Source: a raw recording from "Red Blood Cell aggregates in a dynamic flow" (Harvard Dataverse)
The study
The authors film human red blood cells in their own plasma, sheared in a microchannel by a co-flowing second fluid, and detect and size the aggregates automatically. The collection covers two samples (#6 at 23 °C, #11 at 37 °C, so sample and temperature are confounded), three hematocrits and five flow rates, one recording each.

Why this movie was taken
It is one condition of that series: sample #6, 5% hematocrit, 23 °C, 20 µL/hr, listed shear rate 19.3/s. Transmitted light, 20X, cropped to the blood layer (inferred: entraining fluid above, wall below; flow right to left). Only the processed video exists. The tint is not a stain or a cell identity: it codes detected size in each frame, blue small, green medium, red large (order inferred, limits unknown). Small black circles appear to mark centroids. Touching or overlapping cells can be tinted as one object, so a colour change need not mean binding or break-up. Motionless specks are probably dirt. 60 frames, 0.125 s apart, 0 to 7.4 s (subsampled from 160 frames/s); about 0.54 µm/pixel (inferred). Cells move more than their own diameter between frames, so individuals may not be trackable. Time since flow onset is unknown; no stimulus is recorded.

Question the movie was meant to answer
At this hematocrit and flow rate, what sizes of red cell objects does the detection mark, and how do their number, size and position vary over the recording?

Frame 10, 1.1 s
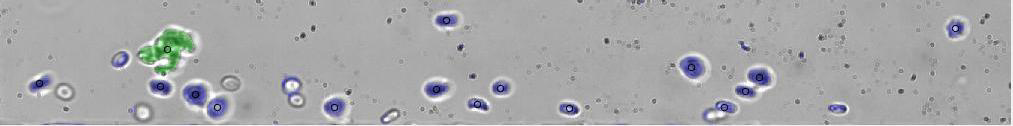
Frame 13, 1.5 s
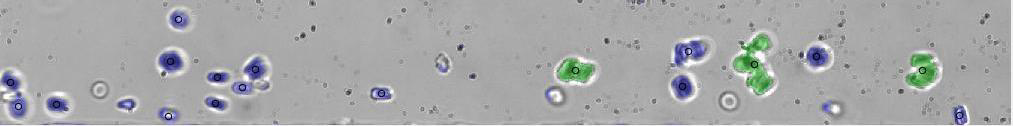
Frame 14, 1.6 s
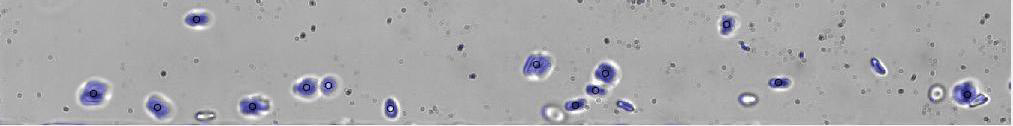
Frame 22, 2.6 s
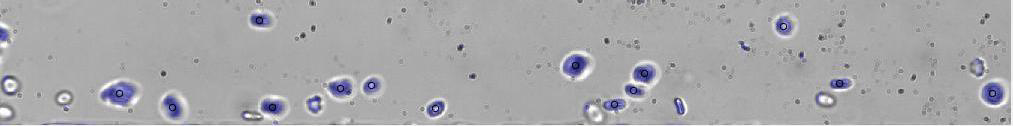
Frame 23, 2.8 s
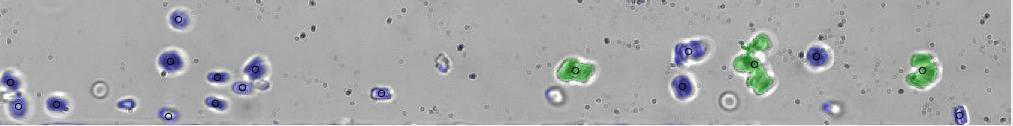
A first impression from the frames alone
Caught-up cells accelerate and escape: a second class of encounter, without passing or capture. Frames: most overtakings leave both speeds unchanged, but in four the slower leader speeds up when the follower comes within roughly a cell or two, and it is not passed. By rough contact-sheet centroids, the cluster's first neighbour goes from about 18 to 27 µm per frame, the second from about 17 to 22 and later 27, and the tilted cell from about 24 to 32. In the small pair the gap shrinks from about 10 to 5 µm and reopens to about 15 µm while the leader gains about 15%. The C-shaped cluster slows by nearly 10% from 3.8 to 5.0 s; the square stack does not slow clearly. Established: in sheared, confined suspensions, close particles can exchange streamlines and reverse their approach. Inference: these may be the true same-depth encounters, with leaders pushed into faster plasma, while constant-speed passes are overlaps at different depths. If so, speed change could separate real contacts from projected ones without depth imaging. The notes treated these cases singly.

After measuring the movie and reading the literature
Three caught-up red cells sped up; cause untested
In one movie of flowing blood, three of 41 tracked objects gained about 40 to 65% in speed while faster neighbours were close, although the flow as a whole was steady; whether the neighbours caused it cannot be told, because depth was not recorded.

What is missing comes first: cell depth, the full 160 frames/s, a non-aggregating control and a second trackable recording. None was available, so cause and contact are untested.

Near the wall of this channel red cells move slowly, and towards the entraining stream they move fast, so objects catch each other up. The first reader proposed that four leaders accelerate when caught. Three do.

The video is out of order: frames 13 and 36 are copies or near-copies of 23 and 47, and two true frames are lost. After correction the flow is steady within about 5%.

Of 41 tracks, the three largest gains belong to named leaders: the cluster's first neighbour (x1.65), its second (x1.49) and the tilted cell (x1.38). The first neighbour goes from 32.5 px/frame at 56 µm to 42 at 15 µm and 54 after the gap reopens; about 13% comes before 23 µm. The tilted cell makes most of its gain beside the stack. The second neighbour jumps without changing lane, but another cell is passing it, and the first neighbour too has a second object going by. Which neighbour matters cannot be told. In the fourth case both cells of the small pair gain alike and the gap never reaches 5 µm.

Among 11 close pairs with measurable speeds before and after, 4 show gains of 1.2 or more, but from just two leaders; 5 show none and 2 are intermediate, so two clean classes are not seen. Gain is larger with a faster object 11-16 µm away, but not significantly once the three leaders are removed. Cells never closely approached can drift as far from the wall without such gains, though the strict sham has only three tracks. The cluster slows by 6-9%; the stack does not.

The best reading is displacement in depth by close encounters. Two leaders start slow for their height and end near its norm; the third does not start clearly slow. Spontaneous lift timed by chance, or joint motion of close cells, remains possible.

Could the data handling produce this? Projection cannot create a speed gain, but it can make cells at different depths look close, so contact may be illusory. Subsampling to 8 frames/s hides the moment of contact, and tint merging shifts some centroids by a few pixels, far less than the gains. No averaging is involved.

The nearest paper opened, PMC6053157, notes overlap in depth but tracks no encounters in the passages read. What is left is three cases in one recording.

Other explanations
1. Solo lift away from the glass or side wall that happens to coincide with an approach (about 0.3). For: almost all objects drift off the wall; early gains precede contact; gains persist; T23 and T38 start slow for their lane and need only have moved in depth. Against: T14 (y 83>65, 39>37) and T9 (71>58, 38>41), never within 40 px of a faster tracked object, drift as far without such gains. Not excluded.
2. Joint motion of close or attached cells (about 0.15). For: T32 and T33 swing around each other and both gain (x1.29, x1.20); both small-pair cells gain. Against: T23 and T38 separate and stay fast.
3. Global flow change: rejected.
4. Frame-order or centroid artefact (about 0.05): the order faults are real, but all three gains survive correction.
5. Two distinct classes that separate real from projected contact: not established. Intermediate gains (1.13, 1.16) exist between unchanged and fast. T25 overlaps T23 to 5 px without visible change, but only two frames after T23 enters, so its earlier speed is poorly known. A halo index gave no clear depth trend.

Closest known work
Nearest opened: PMC6053157 (passages read). Same: group, two-fluid device, 20X, 160 frames/s, overlap at different depths acknowledged. Differs: averaged velocities, no encounters tracked. Left as new: three tracked leader accelerations in one recording, cause untested.
Abstract openings only: PMC4208634 (simulated passing red cells displace leukocytes in round channels); PMC9606212 (platelet motion across sheared red cell suspensions).
From memory, not found or read: wall-induced swapping trajectories of spheres, and pairwise displacement of sheared vesicles and red cells; leads only (searches).

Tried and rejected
Global flow pulsation (rejected). Frame disorder as cause (faults real, effect survives). In-plane lane change alone (too small). Halo as depth proxy (noisy and contaminated by neighbours). First segmentation merged touching cells and was replaced. T38 is printed only to frame 47; later frames are T43 in a check. Automatic tracking of other movies failed its positive control. Corrected from my first draft: 41 tracks, not 40; T21 does not start clearly slow for its lane; T9 and T14 are not closely approached rather than strictly isolated.

